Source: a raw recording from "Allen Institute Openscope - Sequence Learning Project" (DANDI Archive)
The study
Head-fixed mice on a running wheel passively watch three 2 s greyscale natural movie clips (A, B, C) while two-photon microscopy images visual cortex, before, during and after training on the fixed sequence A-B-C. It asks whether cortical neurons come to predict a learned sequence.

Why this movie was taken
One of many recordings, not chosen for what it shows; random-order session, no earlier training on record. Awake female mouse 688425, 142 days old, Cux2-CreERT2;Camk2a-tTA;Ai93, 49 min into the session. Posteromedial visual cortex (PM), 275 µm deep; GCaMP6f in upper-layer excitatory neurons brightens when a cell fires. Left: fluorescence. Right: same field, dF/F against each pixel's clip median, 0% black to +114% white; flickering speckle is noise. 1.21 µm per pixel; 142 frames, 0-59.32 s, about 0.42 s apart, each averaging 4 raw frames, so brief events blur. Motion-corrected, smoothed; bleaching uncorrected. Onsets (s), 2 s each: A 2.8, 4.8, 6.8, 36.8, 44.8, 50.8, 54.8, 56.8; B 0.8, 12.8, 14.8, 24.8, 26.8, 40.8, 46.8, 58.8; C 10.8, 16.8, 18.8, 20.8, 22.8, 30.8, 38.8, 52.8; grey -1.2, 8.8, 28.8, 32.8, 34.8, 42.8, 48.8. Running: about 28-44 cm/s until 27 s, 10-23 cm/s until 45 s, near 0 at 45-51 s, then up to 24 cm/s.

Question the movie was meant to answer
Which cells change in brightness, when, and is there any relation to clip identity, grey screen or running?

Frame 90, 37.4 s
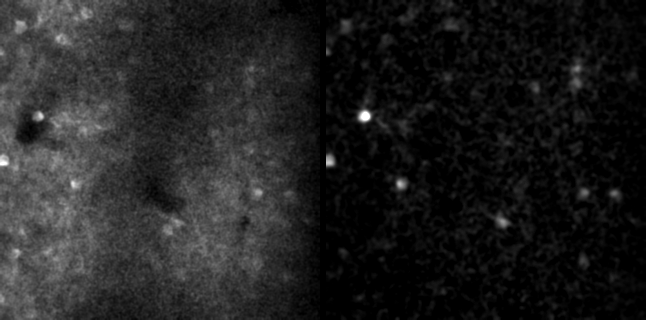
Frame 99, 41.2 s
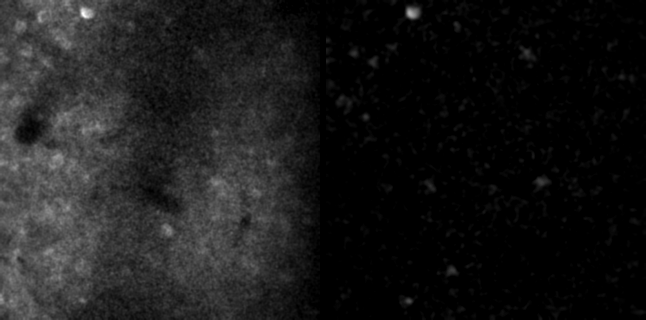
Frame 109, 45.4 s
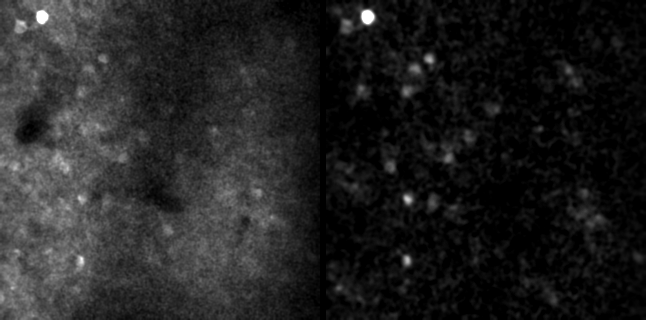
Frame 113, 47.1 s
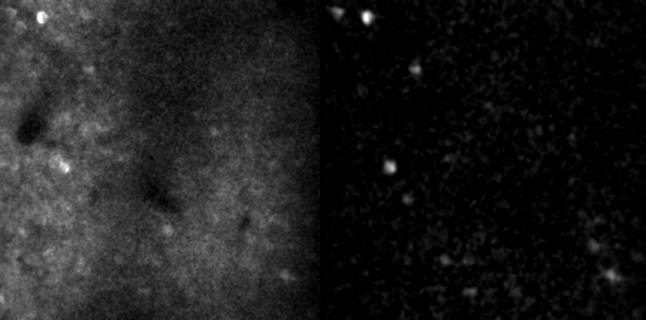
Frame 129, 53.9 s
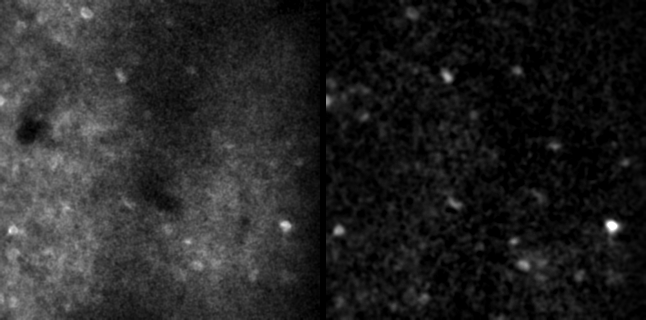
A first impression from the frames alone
A neuron stays active for about 8 s across B, grey and A, around the stop in running. Frames: a soma at one place is faint at 40.4 s, bright at 42.1 and 43.8 s, saturated at 45.4 s, bright at 47.1 and 48.8 s, and dimmer at 50.5 s. It spans B, grey, A, B and grey, and the median event here is only 1.3 s. Established: isolated GCaMP6f transients decay within about a second, so sustained brightness implies repeated spiking. Inference: its span covers slower running and near-rest (45-51 s) and ends as running resumes, so it may follow behavioural state or arousal. It starts before the stop, so slowing, internal state or spontaneous firing are alternatives. Population counts hid any such cell.

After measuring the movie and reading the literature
One brain cell active while mouse stops running
One cell in a visual area of a mouse's brain glowed steadily for about five seconds, almost exactly while the animal stopped running, but other cells stayed bright just as long during fast running, so this single stop cannot show that stopping caused it.

The test that would decide this, the same cell at many stops with pupil size, cannot be run: the clip holds one stop. The claim kept is therefore small: 1 of 134 active cells had a plateau of about 5 s that coincided with 1 of 1 stop.

The cell is real. Near the top left corner of this posteromedial field, a soma with a dark nucleus is quiet for 40 s and then becomes one of the brightest in the movie. The first reader, seeing sampled frames, joined separate events: brief ones at 40.4, 41.7 and 43.8 s, near-baseline values at 41.2 and 44.6 s, then a plateau from 45.0 to 50.1 s, gone by 51.7 s. Display clipping hides its true height and flatness, and averaging could merge short transients, but neither makes the signal. Motion is 0.3 px or less and background match barely changes. Falls lasting under about a second imply continued spiking during the plateau (inference). It is not tuned to a clip: onset is within a frame of clip A, but 7 of 7 other A showings evoke little or nothing.

Does it follow rest? Evidence divides. Against: long bouts are common, 19 in 18 cells, 13 of them during fast running; 4 of 19 are centred in the stop, p 0.12. The population is no more active in the stop than usual, and the number of cells negatively correlated with speed is not beyond joint-shift chance, p 0.15-0.36. For: this cell's correlation with speed is -0.69, and a second cell's is -0.78, which no cell reached in 132 shifts; two such cells arise in 3.8% of shifts; 5 cells beat all shifts where about 1 is expected; and 3 of 8 plateaus of 3 s or more sit in the stop, p 0.04. All these cells were picked after looking, and one slow speed trace gives few independent shifts.

Other movies add little. In the same field three days later, with the mouse still, the position is silent, but the soma may be out of plane. In area LM of the same mouse, 0 of 58 cells rise after a stop. None of five movies has a 3 s plateau.

I put a bout unrelated to rest at about 0.5 and real negative running or arousal modulation at about 0.4; cause is untested. Either is ordinary. Allen recordings that include Cux2 layer 2/3 cells and PM already show many cells negatively correlated with running, and an average that is often negative in PM during stimuli (PMC8967903). What is left as new is one coincidence. The cell's full-session trace against every stop would settle it.

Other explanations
Running or arousal modulation (about 0.4): evidence above. Speed and arousal cannot be separated; pupil not supplied, speed only as 3 s means.
Clip response (0.04): plateau onset (45.0 s) comes within one frame of clip A onset (44.8 s), which favours it, but 7 of 7 other A presentations give means of -0.02 to 0.16, the highest being the decay tail at 50.8 s. For B, 5 of 7 measured presentations are at 0.02 or less; 40.8 s (0.56) and 46.8 s (0.81) are not. A clip response gated by rest is not excluded, but activity continues through B and grey.
Focus or motion artefact (0.03): shifts 0.3 px or less, onset within one frame, neighbouring somata not brightened in step.
Bleaching or drift: return to baseline by 54 s speaks against it.
Unhealthy or filled cell (0.03): ring shape and return to baseline argue against it.

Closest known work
Nearest: PMC8967903 (passages opened). Allen calcium imaging, including Cux2 layer 2/3 cells and area VISpm. All regions held neurons negatively correlated with running; the average was often negative in VISam, VISpm and VISrl during stimuli; results with pupil size were almost identical. Same: area, cell line, sign. Differs: session-long correlations rather than one plateau at one stop. Left as new: only this cell's single-stop timing, which is one anecdote.
PMC11888233 (passages opened): V1; 528 of 591 locomotion-tuned cells have positive gain, leaving a minority better at rest. Differs: area and stimulus.
PMC9512619 (passages opened): GCaMP6f cells including VISpm and Cux2 show four response types, differing in direction, size and duration, around spontaneous fidgets. Differs: fidgets, not stops.
PMC8376248 (passages opened): fewer than half of layer 2/3 visual-cortex cells stay active across any two sessions; an ordinary possible reason for silence three days later.
PMC12796763 and PMC11289260: openings in search results only, not opened.

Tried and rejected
One 8 s plateau: rejected, three events and then a plateau.
Fixed clip locking: rejected on 7 of 7 other A presentations.
Focus, motion, bleaching: not supported.
Population-wide recruitment at the stop: not found; the same measure finds other windows with up to 7 raised cells.
Excess of negatively speed-correlated cells: not significant by count (p 0.15-0.36), but the extreme cells are unusual, so my first draft's claim that chance explains this cell was narrowed.
Matching to day 145: the field matches (block correlations 0.77-0.91; soma contrast correlation 0.65 against -0.09 shuffled), but the target's contrast drops from 0.26 to 0.02, so its silence is weak evidence. Only 16 of 131 positions of active cells are active there (2.3% at random positions).
Lack of plateaus in other movies: not attributable to state, since brightness, depth, area and mouse differ.

